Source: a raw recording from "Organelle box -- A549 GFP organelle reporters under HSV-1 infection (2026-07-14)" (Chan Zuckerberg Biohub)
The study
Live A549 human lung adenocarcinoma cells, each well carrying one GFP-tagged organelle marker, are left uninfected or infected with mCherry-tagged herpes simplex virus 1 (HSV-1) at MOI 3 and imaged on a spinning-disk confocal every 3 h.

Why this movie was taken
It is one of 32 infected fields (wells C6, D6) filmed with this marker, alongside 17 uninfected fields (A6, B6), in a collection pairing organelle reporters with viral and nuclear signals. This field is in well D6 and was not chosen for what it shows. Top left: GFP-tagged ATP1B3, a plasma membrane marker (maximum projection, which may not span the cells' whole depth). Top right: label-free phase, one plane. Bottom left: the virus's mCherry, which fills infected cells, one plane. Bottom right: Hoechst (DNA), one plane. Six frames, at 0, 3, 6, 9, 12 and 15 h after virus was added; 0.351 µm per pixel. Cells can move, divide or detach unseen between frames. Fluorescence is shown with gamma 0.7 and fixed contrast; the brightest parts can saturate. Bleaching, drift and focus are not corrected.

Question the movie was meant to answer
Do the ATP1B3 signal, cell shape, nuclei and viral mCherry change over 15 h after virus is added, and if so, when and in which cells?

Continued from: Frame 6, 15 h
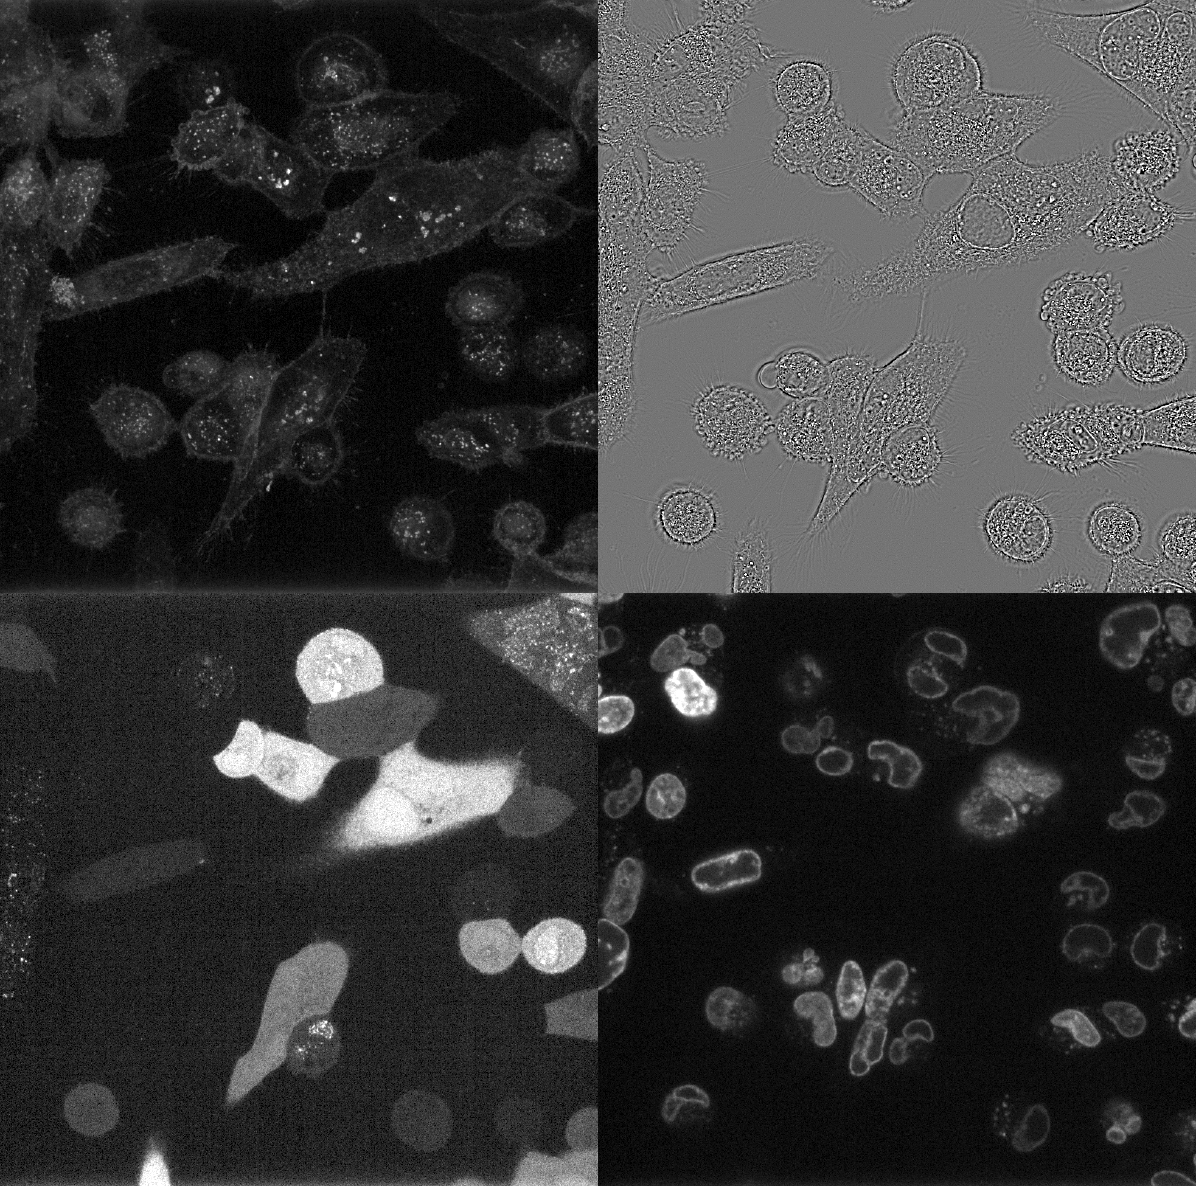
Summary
These A549 cells begin as a spread epithelial sheet. ATP1B3, a subunit of the Na⁺/K⁺ pump, lines their surfaces and marks perinuclear puncta. At 0 and 3 h the cells still migrate, without detectable viral mCherry. By 6 h many contract, bleb and leave retraction fibres, opening the sheet; the first mCherry is barely detectable in one cell. Viral expression is clear in about seven cells at 9 h, intensifies at 12 h and reaches many more by 15 h, when cells cover only about half the field.

Nuclei change alongside: many become hollow, rim-stained or crescent-shaped. In other HSV-1 work, growing replication compartments push host chromatin to the nuclear edge (PMC6832731). Cells start out of step, as is usual even at similar MOI (PMC5671993); late starts could include secondary spread. Contraction is partly reversible: one cell flattened at 9 h, rounded again by 12 h and turned mCherry-positive only at 15 h. Between 6 and 9 h the first positive cell may have fused with its large neighbour, since one evenly filled outline then held two nuclei; overlap is not excluded.

ATP1B3 signal per cell-covered area falls to about one-third by 15 h, in mCherry-positive and negative cells alike. Host shutoff, which destroys cellular mRNA and suppresses transcription (PMC7925104), plus turnover is a plausible cause, but is not shown here.

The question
Yes, all four change, though at different times. Cell shape changes first, at 6 h, in many cells including mCherry-negative ones. mCherry rises from 6 h in one cell, in several at 9 h, and in many at 12–15 h. Hollow nuclei appear in two cells at 6 h, both positive by 9 h if the first cell's nucleus is the one within the large central outline, and then spread; some precede visible mCherry. ATP1B3 dims progressively from 6 h, while large bodies appear in a few strongly positive cells at 12–15 h.

Three uninfected fields instead close their gaps, continue dividing, stay mCherry-negative, show almost no hollow nuclei and keep about two-thirds or more of their ATP1B3 signal at 15 h. Two other infected fields, one from the second infected well, show the same opening and dimming. Virus is therefore the likely cause of these changes, and bleaching can explain only part of the dimming. Projection depth in rounded cells, which cells are infected before mCherry appears, and order within 3 h gaps remain uncertain.

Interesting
1. Visible damage precedes the reporter by hours. The cell above the bright pair on the right has a crescent nucleus from 9 h but only faint mCherry at 15 h; another round cell nearer the right edge has a similar nucleus and only doubtful mCherry. Slow reporter accumulation is likelier than stress. Moderate confidence. Stain for ICP4 and ICP8 after imaging.

2. Pump signal falls even in mCherry-negative cells. They may be infected before the reporter shows, or lose protein by another route. High confidence in dimming beyond that in uninfected fields; low in its cause. Measure total and surface ATP1B3, with a vhs-null virus as comparison. The large bodies are a separate, weaker effect: an uninfected flat cell in another field also gathers bright puncta. Co-label EEA1 and LAMP1.

3. Punctate mCherry appears in one round cell at 9 h, then at 12–15 h in flat cells at the upper and left edges. It could be virus clusters, engulfed infected-cell debris or lysosomal signal. Three uninfected fields show none through 18 h, so ordinary autofluorescence is less likely. Low confidence in its identity. Label capsids and LAMP1, and block spread with neutralising antibody.

